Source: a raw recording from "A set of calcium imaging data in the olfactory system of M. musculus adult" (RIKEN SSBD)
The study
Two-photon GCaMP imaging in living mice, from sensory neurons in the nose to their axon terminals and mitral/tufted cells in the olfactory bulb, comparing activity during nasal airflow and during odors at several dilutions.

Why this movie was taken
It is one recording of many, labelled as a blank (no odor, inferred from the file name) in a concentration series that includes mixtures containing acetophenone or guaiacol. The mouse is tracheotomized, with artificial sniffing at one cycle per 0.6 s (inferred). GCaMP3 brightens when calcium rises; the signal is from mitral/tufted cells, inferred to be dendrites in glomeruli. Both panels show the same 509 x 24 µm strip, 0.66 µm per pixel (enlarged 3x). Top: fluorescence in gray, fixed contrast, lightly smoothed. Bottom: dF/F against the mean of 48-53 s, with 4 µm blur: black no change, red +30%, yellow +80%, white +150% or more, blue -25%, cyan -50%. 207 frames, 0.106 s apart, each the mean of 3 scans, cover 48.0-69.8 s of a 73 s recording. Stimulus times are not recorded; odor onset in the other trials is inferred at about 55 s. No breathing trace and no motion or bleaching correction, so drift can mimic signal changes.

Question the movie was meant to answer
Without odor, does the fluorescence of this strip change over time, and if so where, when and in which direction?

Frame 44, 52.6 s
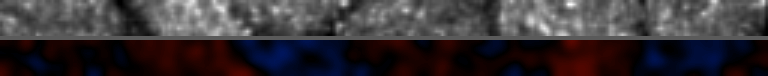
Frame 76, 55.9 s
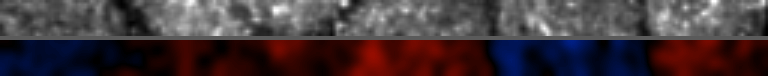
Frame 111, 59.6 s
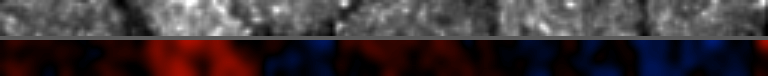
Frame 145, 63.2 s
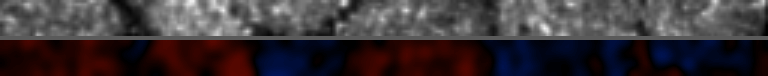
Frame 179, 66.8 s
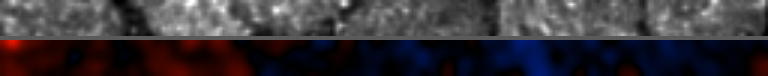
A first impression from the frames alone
Two glomeruli respond in the blank trial, with onsets near the apparent valve opening and closing. Seen: in a trial labelled blank, the glomerulus past the first gap reaches about 22% at 55.5 s and about 27% near 56.8-57.3 s. The middle stretch reaches about 32% near 56.2 s and rises again at 61.5 s. The notes place response onset in odor trials at 55.3-55.6 s and the start of collapse near 61.4 s, in the same two glomeruli. Inference: tufts are driven by trace odor, or by a pressure or flow step acting on mechanosensitive sensory neurons. If such no-odor drive is common, dF/F in the weakest dilutions of this series would contain it.

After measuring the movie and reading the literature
Two glomeruli react in one no-odor trial
In the one available trial labelled as having no odor, two of six imaged patches of a mouse's olfactory bulb brightened at the moment odor starts in other trials, and one of them brightened again six seconds later, when odor would stop; the cause, whether trace odor, a pressure change or a wrong label, is untested.

This rests on one blank trial in one mouse, and the tests that would settle the cause (more blanks, pressure and vapor at the nostril, the valve log) could not be run.

A blank should show only the rhythm that artificial sniffing imposes on mitral and tufted cell dendrites. Here two of six glomerular stretches also brighten, at 55.4-55.5 s, within one or two frames of the onset in all four odor trials opened. With the sniff ripple averaged out, the glomerulus past the first gap (G2) reaches 17% and the middle stretch (G4) 20%. G2 is still 6-7% up near 61 s. G4 returns to baseline by about 60 s, then bursts again to 13%, crossing threshold at 61.54 s as G2 falls. None of ten baseline traces, from five movies, has a sniff cycle above 10%. The gray panel shows the same three peaks, and sharpness and position are stable, so blur, baseline division, motion or focus is unlikely to have made them. Two corrections to the first reader: the 22-32% peaks include normal ripple, and the second event is in G4 only. A fifth stretch has a weak late bump of 8%.

The double alignment makes it likely that the stimulus apparatus did something; this is inferred. What reached the nose is untested. I favour trace odor or solvent smell at about 50%, because G4 and G2 are the two strongest early responders in four of four odor trials, as in the blank, and because G3 and G5, strongly driven by sniffing, do not change amplitude or phase.

Several measurements go against this. Sniff phase in G2 moves 75-169 degrees in four of four odor trials and 6 degrees in the blank. G3, third in every odor trial, is silent; G1 is not suppressed. Outside G2 and G4 the blank map does not resemble the odor map (r about 0), and matches sniff amplitude somewhat better (0.47). Nor does trace odor predict an offset burst in G4 alone. A pressure step on selected inputs (about 30%) fits the phase and the offset burst; a mislabelled or very dilute trial (about 12%) remains open.

The nearest paper opened, PMC6768483, reports lateral-bulb sensory axons responding to pressure changes and after weak odors. What is left as new is small: a single case in mitral/tufted dendrites. The source paper could not be read and may already plot this blank. The claim that such drive contaminates the weakest dilutions is untested. The safe conclusion is that this blank should not be used as a zero-stimulus reference.

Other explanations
1. Pressure or flow step acting on selected mechanosensitive inputs (about 30%). For: events near both presumed switches; sniff phase stays near its no-odor value in G2 and shifts only 28 degrees in G4; within G2 and G4 the response follows sniff amplitude (r = 0.82, 0.78); PMC6768483 shows pressure-driven glomeruli. Against: G3 and G5, equally sniff-driven, keep amplitude and phase; G2 stays up about 6 s; that paper did not see it in dorsal glomeruli (region here not stated). Untested: no pressure record.
2. Offset burst as release from inhibition after trace odor (sub-case; about even with pressure for that burst). For: G4 is at baseline by about 60 s while G2 is still 6-7% up. Against: no quick G4 rebound in 4 of 4 odor trials. Untested.
3. Mislabelled or very dilute odor trial (about 12%): labels are inferred from file names; against it, points a-c above. Untested.
4. Spontaneous event (about 5%): against it, 0 of 10 baseline traces and double alignment; but only one blank and short baselines.
5. Motion, focus, bleaching or display artefact (about 3%): checks speak against it.

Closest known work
PMC6768483 (opened, passages): nearest. Sensory axon glomeruli of the lateral bulb respond at delivery and at removal, chiefly at low concentration, and to clean-air/vacuum pressure change. Same: glomerulus-specific activity at stimulus switches, without odor. Different: sensory axons, freely breathing, vacuum-driven, not seen in the dorsal bulb. Left as new: one blank in mitral/tufted dendrites under artificial sniffing, with a sustained response in one glomerulus and a two-burst response in another.
PMC13116878 (opened, passages): glomerulus-specific basal activity driven partly by airflow, little by ambient odor; no valve-locked events in the passages read.
PMC3578271 (not opened): juxtaglomerular neurons code odor onset and offset; different cells, odor present.
PMC3027679 (not opened): nasal flow rate reshapes odor responses in rat; no blank event in the opening shown.
PMC8691435 (not opened): clean-air pulses evoke glomerular patterns in honey bee; different animal.

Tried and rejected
- Second blank: _12 not available.
- General sniff-strength change: not supported; G3 and G5 amplitude and phase unchanged.
- Lateral motion and focus change: no sign.
- The strip-wide map correlation as evidence for odor: withdrawn as independent support, because it vanishes outside G2 and G4.
- Relative brightness (gray mean 94 against 58-63) to order trials or infer carry-over: dropped; contrast may be set per movie.
- Blank size against the weakest dilution: untested. The only 1:8100 movie peaks at 136% in G2 and 107% in G4, so that label does not give total odor dose. Window means at 55.4-57.8 s are blank 13.6 against 108.2 in G2 and 14.9 against 36.5 in G4.

